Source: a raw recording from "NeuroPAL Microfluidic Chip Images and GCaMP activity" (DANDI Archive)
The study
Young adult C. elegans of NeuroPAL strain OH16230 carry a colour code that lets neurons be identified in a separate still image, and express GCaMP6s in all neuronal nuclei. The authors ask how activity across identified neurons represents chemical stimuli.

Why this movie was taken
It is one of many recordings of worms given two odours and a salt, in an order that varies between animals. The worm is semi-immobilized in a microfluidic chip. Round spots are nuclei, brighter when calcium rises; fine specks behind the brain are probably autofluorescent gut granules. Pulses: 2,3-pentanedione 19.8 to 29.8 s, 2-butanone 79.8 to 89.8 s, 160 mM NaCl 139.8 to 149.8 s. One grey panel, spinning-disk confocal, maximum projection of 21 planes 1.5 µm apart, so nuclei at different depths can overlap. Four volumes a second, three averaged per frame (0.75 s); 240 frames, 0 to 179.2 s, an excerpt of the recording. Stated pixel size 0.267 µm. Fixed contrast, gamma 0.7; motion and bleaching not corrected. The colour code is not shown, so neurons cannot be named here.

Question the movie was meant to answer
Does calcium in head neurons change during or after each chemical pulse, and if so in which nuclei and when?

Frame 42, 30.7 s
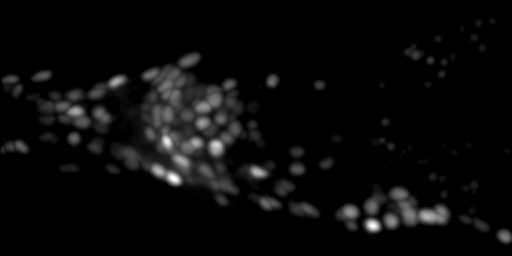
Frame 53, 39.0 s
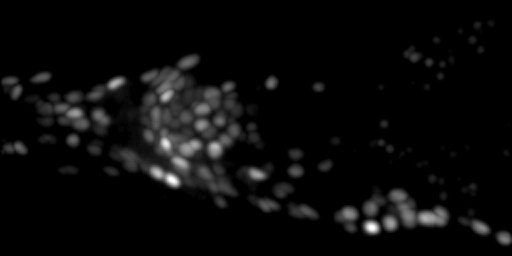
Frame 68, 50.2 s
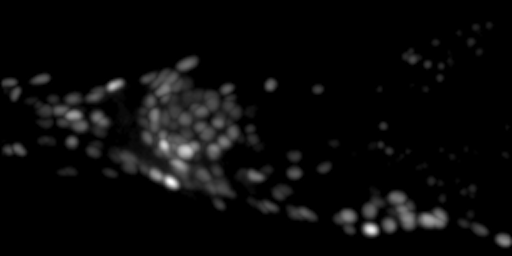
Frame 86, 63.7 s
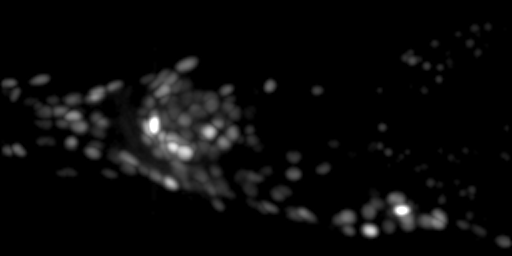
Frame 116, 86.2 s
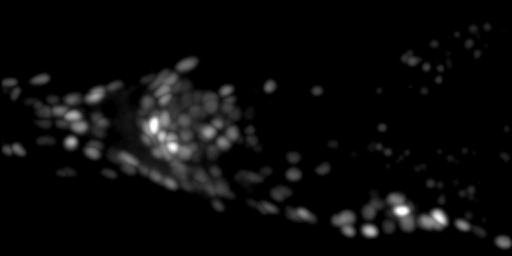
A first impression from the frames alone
One nucleus is suppressed by two odours and by salt, with a different release each time. Seen: its calcium falls within a few seconds of each pulse and begins refilling within about 1 s of each removal. It climbs slowly after pentanedione, overshoots near 96 s after butanone and returns without overshoot after salt. Established: AWC-ON and AWC-OFF split these odours, and ASE senses salt, so no single textbook sensory cell predicts all three. Inference: this is either a convergence interneuron, a broadly tuned sensory cell, or left and right nuclei overlapping in projection. The three release shapes could encode stimulus, order or network state.

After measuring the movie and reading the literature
One nucleus dims to three chemicals, possibly AWC
One head nucleus in this worm loses calcium during two odours and a salt and recovers at a different speed after each; similar nuclei in three of five other worms suggest, without proving, that it is one of the paired AWC smell neurons.

What could not be tested comes first: the nucleus cannot be named, its depth cannot be checked, and there is no buffer-only pulse. Identity and cause are therefore inference.

The observation is confirmed. In one worm, one nucleus at the ventral edge of the lateral ganglion falls in 3 of 3 pulses: after unmixing, 67 to 25 with pentanedione, 77 to 22 with butanone and 52 to 23 with salt. Each fall appears 1.2 s after nominal onset and each rise 1-2 s after nominal end. Half-recovery takes 10.7, 1.7 and 2.4 s, with an overshoot only after butanone. It is the only 1 of 93 spots falling more than 25% to both odours. The salt fall is less secure, because a network-wide switch and a dimming neighbour coincide with it.

The first reader offered a convergence interneuron, a broad sensory cell or overlap, with release set by stimulus, order or state. Other worms narrow this. Counting main, 6 nuclei in 4 of 6 movies fall to all three chemicals, refill quickly after salt, and refill quickly after one odour but slowly after the other. Four are slow after pentanedione and two after butanone, across different orders. In other6 the two kinds sit on opposite sides of the same worm, which neither order nor one shared state would give. The natural reading is the AWC pair, and the candidate would be AWC-OFF.

Several measurements go against it. other5 shows the same kind on both sides. other4's opposite nucleus oscillates and is no clean complement. other6 has an extra pentanedione-slow nucleus on one side. other2 has no salt fall. In other3, 20 of 61 spots fall to both odours in a network change, and a nucleus falling to all three refills at similar speeds. AWC is therefore put at about 70%, AWC-OFF at about 45%.

The nearest paper opened, PMC12324235, says both AWC neurons respond to both odours and cites the source paper for it. Fast and slow release are known dose-dependent forms in AWC-ON (PMC4935464). In what could be read, AWC-ON is scored as rising to 50 mM salt (PMC4577979), so a fall at 160 mM would differ, as would opposite release speeds for the two odours. The source paper could not be opened and may plot both.

Maximum projection could have merged two nuclei; averaging to 0.75 s could not create these drops; the excerpt gives one pulse per chemical. Colour identification, unprojected volumes and buffer and osmolarity controls would decide it.

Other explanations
1. Left and right AWC, or AWC and another nucleus, stacked in projection: about 25% as a contributor. For: main appears lateral, and pentanedione release is a small fast step plus a ramp. Against: single side-separated nuclei in other5 and other6 fall to all three, so stacking is not needed. Not excluded.
2. Interneuron driven by AWC or by several sensory cells: about 15%. For: it lies among state-following neurons, and more than one nucleus per side can show the pattern (other6). Against: 1.2 s onset and no abrupt change at the 51 s network switch.
3. Another tonically active sensory cell, such as ASK or ASER: about 10%. For: ASER is a salt OFF cell (review), and benzaldehyde removal drives ASE. Against: no known left-right complement for these odours (established knowledge).
4. Flow, focus or valve artefact: under 5% for the odours, about 15% for the salt fall. For: no buffer pulse; onset transients in other3. Against: 1 of 93 spots in main and odour-specific release.
5. Network state setting the refill size. Not excluded in main: pentanedione and salt fell in one network state and butanone in the other, so missing salt overshoot may be a state effect.
6. Bleaching: rejected, the changes are reversible and time-locked.

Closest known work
Nearest: PMC12324235 (opened in passages): both AWC neurons respond to pentanedione and butanone, citing the source paper and unpublished data. Same odours and presumed cells; the passages read give no release times and no salt.
PMC4935464 (opened in passages): AWC-ON falls to butanone, overshoots after 11 nM-11 uM and recovers slowly above 11 uM. Same release forms; it differs in one odour and one named cell.
PMC8045692 (opened in passages): butanone AWC-ON, low pentanedione AWC-OFF, intermediate pentanedione AWA and AWC; ASEL salt ON, ASER salt OFF. No AWC salt suppression in the passages read.
PMC4577979 (opened in passages): AWC-ON scored as rising to +50 mM NaCl, opposite in sign to the fall here at 160 mM.
PMC6692327 (opened in passages): states the strict butanone/pentanedione split.
PMC6894930 (opened in passages): attractive odour inhibits AWC; no AWC fall to NaCl in the passages read.
Left as new, if identity holds: the fall to 160 mM salt and the opposite release speeds for two odours.

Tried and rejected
Pulse order as sole cause: rejected across 3 orders. One global network state as sole cause: argued against by opposite releases in 1 worm (other6), not rejected in general. Drift, splice and saturation: the largest step is 0.4 px, no frames repeat, and the candidate ROI averages at most 89 of 106.8 units with the ROI of a check, so its trace is not clipped as a whole. Neighbour bleed: unmixing keeps and deepens the 3 drops. Different nuclei dimming in different pulses: centroids argue against, stacking in depth not excluded.
Selection by refill: repeated with drop alone. It re-found the 5 nuclei, but also many slow or state-driven spots (20 in other3, 8 in other4, 7 in other5) that do not follow the fast/slow split, several with high sham rates. My first count of 5 of 5 movies was too generous and is withdrawn.
Projection, averaging and excerpting: maximum projection could merge nuclei; averaging three volumes to 0.75 s limits timing to about one frame but cannot make a multi-second drop; the excerpt gives one pulse per chemical.
Two last searches were refused.

